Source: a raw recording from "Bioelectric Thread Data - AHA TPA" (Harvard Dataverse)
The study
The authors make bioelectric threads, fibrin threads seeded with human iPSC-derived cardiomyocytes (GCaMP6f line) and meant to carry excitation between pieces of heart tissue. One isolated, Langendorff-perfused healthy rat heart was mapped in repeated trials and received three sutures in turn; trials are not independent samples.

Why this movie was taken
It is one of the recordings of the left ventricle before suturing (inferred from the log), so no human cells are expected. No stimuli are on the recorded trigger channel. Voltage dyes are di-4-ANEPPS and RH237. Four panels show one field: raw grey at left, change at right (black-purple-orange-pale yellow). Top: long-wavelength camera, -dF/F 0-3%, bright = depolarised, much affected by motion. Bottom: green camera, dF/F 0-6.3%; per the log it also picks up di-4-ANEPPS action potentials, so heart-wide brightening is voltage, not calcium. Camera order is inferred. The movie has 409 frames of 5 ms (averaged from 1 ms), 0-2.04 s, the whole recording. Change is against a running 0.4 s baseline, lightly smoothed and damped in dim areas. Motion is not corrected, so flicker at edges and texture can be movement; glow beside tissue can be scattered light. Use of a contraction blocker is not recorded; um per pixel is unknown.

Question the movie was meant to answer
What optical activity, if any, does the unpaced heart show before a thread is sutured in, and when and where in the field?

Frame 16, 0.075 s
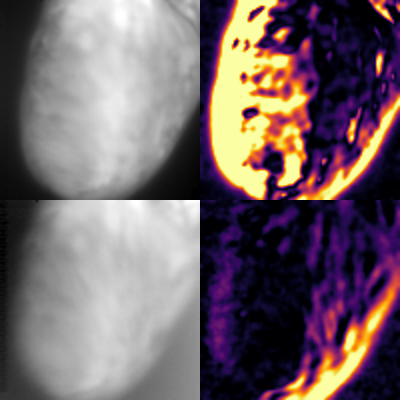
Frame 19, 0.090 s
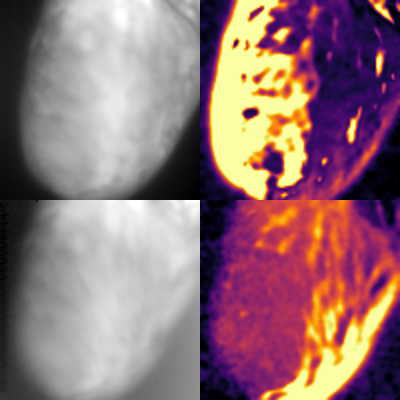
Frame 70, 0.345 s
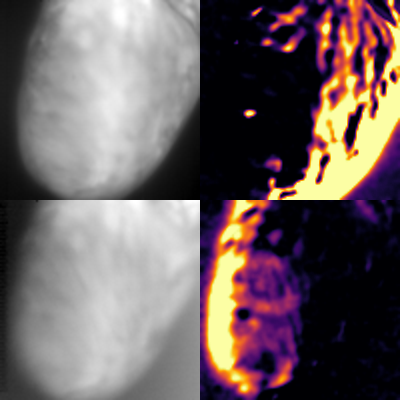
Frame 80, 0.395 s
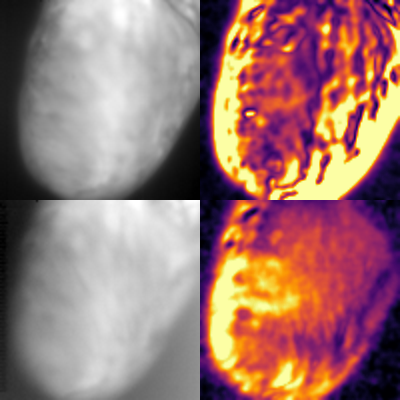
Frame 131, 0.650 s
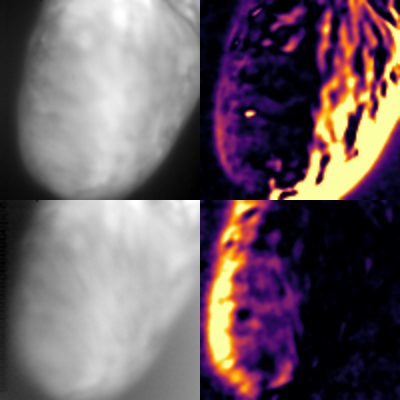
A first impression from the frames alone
A basal corner flashes 45 ms before every ventricular beat and stays nearly silent during the beat. Seen: the corner brightens for about 5-10 ms near 0.035, 0.350, 0.660, 0.970, 1.270, 1.595 and 1.905 s. Seven ventricular upstrokes follow, each 45 ms later to within the 5 ms sampling. Flash and beat intervals match one for one, including the 300 and 325 ms cycles. At 1.320 s the corner is much dimmer than the ventricle. Known: atrium and ventricle are separated by the fibrous ring and linked through the AV node, which delays conduction by tens of milliseconds. Inference: the corner is atrium and the unpaced rhythm is supraventricular. The background describes no atrial signal, so this would be an internal timing marker for telling thread-conducted beats from intrinsic ones in later trials.

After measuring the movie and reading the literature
Upper heart chamber flashes before each ventricular beat
In recordings meant to show only the main pumping chamber of one rat heart, a small lobe at the edge of the view fired before all 38 natural beats examined, and when the ventricle was paced it instead fired after 7 of 10 beats, as expected of an atrium joined to the ventricle by the heart's normal slow relay.

What could not be tested comes first: there is no atrial electrogram, atrial pacing or tissue label, sampling is 5-8 ms, and all recordings are of one heart. The image-shift control for motion turned out too insensitive to use.

The flash itself is real. In 004 a small area at the top right brightens for about two frames before 7 of 7 ventricular beats, with a lead of 46.6 ms (SD 1.4), and keeps step through the uneven 300 and 325 ms cycles to within a frame. It is far outside random draws and absent from five control regions. The raw images show it too: green brightens while the long-wavelength panel darkens, at every flash in 004, 003, 005, 006 and 007, as membrane voltage should do. In 002, with another filter, the darkening is not seen. The weak second bump during the beat fades with distance from the ventricle, like scattered light.

The lobe is visible in all five other movies opened. Across the five unpaced movies a flash precedes 38 of 38 beats, or 36 of 38 at a stricter threshold. One extra flash falls too near the end of 003 for its beat to be recorded. The lead is steady within a trial but ranges from 35 to 67 ms between trials. Longer leads go with faster rates, but dye age, suturing and orientation changed as well, so the reason is open.

The most telling trial is the paced one, 005. The ventricle answers 10 of 10 pulses; the lobe precedes none of these beats, follows seven by 48-72 ms, and skips the second, sixth and tenth. Ventricular muscle should not skip captured beats, and motion or scattered light should follow each one. Atrium reached backwards through a slow relay fits. That this relay is the AV node is inferred. Phase locking alone is not decisive, since 5% of simulated independent clocks matched it, but the mixed 200 and 380-395 ms intervals do not fit one clock. The two flashes after a skipped beat may be sinus escape.

So the lobe is very probably atrial and the unpaced rhythm supraventricular. This is ordinary physiology. AV intervals are measured routinely in isolated rat hearts (nearest: PMC3984226), and optical AV delay with Wenckebach block is published in rabbit (PMC10154624). The dataset record does not mention it and no source paper was found.

What remains is practical: in these files an unpaced beat preceded by the lobe, including 16 of 16 beats in the two suture-1 trials, most likely came from the atrium. A fixed 45 ms should not be used as the criterion.

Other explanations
1. Early basal ventricle or outflow muscle (about 3%). For: lies at the base. Against: ventricle and lobe are 35-67 ms apart although the ventricle crosses the field within about 10 ms; in 005 the lobe skips beats 2, 6 and 10 while the ventricle is captured.
2. Motion, including atrial contraction (about 1%). Against: two-frame transient, opposite signs in the two cameras in five of six movies. The shift test cannot exclude it.
3. Venous myocardial sleeve rather than appendage: electrically atrial, so the reading stands; not tested.
4. In 005, an independent sinus clock. For: 5% of simulated clocks match the phase locking, and the two intervals spanning a missed beat, 395 and 376 ms, are near the spontaneous 396-414 ms of later trials, so those two flashes could be sinus escape. Against: atrial intervals of 395, 200, 204, 376, 220, 203 ms do not fit one clock; six of seven flashes lie within 4 ms after the ventricle; Rayleigh p about 0.001 for seven events.
5. In 005, a direct stimulus effect on atrium: electrode site unrecorded, so not excluded by timing; a 70 ms latency with skipped beats makes it unlikely. Neither 4 nor 5 would make the lobe ventricular.

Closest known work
Nearest: PMC3984226 (opened), excised rat hearts, AV interval measured in sinus rhythm from a right-atrial and a ventricular electrode, with RH237 optical mapping. Same: rat, ex vivo, atrium-to-ventricle delay. Differs: electrodes rather than an incidental optical lobe; passages read give percentage changes, not an absolute delay.
PMC10154624 (opened): rabbit, di-4-ANEPPS, optical atrial, nodal and ventricular upstrokes, Wenckebach block on atrial pacing. Differs: rabbit, cut open, antegrade.
PMC8222999 (opened): di-4-ANEPPS transiently prolongs PQ in rabbit; cites PQ prolongation with transient AV block in stained rat hearts. Relevant to the long lead in 002, dye just added.
PMC4848716 (opened): isolated rat heart Wenckebach cycle length and P-to-QRS time; electrodes, antegrade.
Search summaries only: PMC4070392 (optical AV delay, rabbit), PMC7252768 (retrograde conduction in patients).
Left as new: nothing physiological; only that these files contain an unannounced atrial signal. No rat report of retrograde 4:3 block was found in two searches aimed at it.

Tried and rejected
The automatic lobe search in 005 picked a wrong region (0,54); its leads (27-86 ms) are noise and discarded. The fixed corner box of 004 misses most of the lobe in 002, 003 and 005, so lobes were placed per movie. The lead window in a check always returns a maximum, so flashes were re-detected independently by threshold. Image-shift as a motion control failed its positive control and is withdrawn as evidence. Rate dependence: cycles 265, 276, 312, 414, 396 ms go with leads 67, 55, 47, 35.5, 37 ms, but order, dye age, suturing and orientation changed together. Propagation within the lobe was not measured.
Processing: averaging 1 ms frames to 5 (or 8) ms broadens and dates events only to a frame. The running baseline, smoothing and dim-area damping act on the change panel, but the flash is also in the raw grey panel (8-bit, gamma 0.7), so they did not create it; amplitudes are not calibrated. The whole recording was used, so excerpting is not an issue.

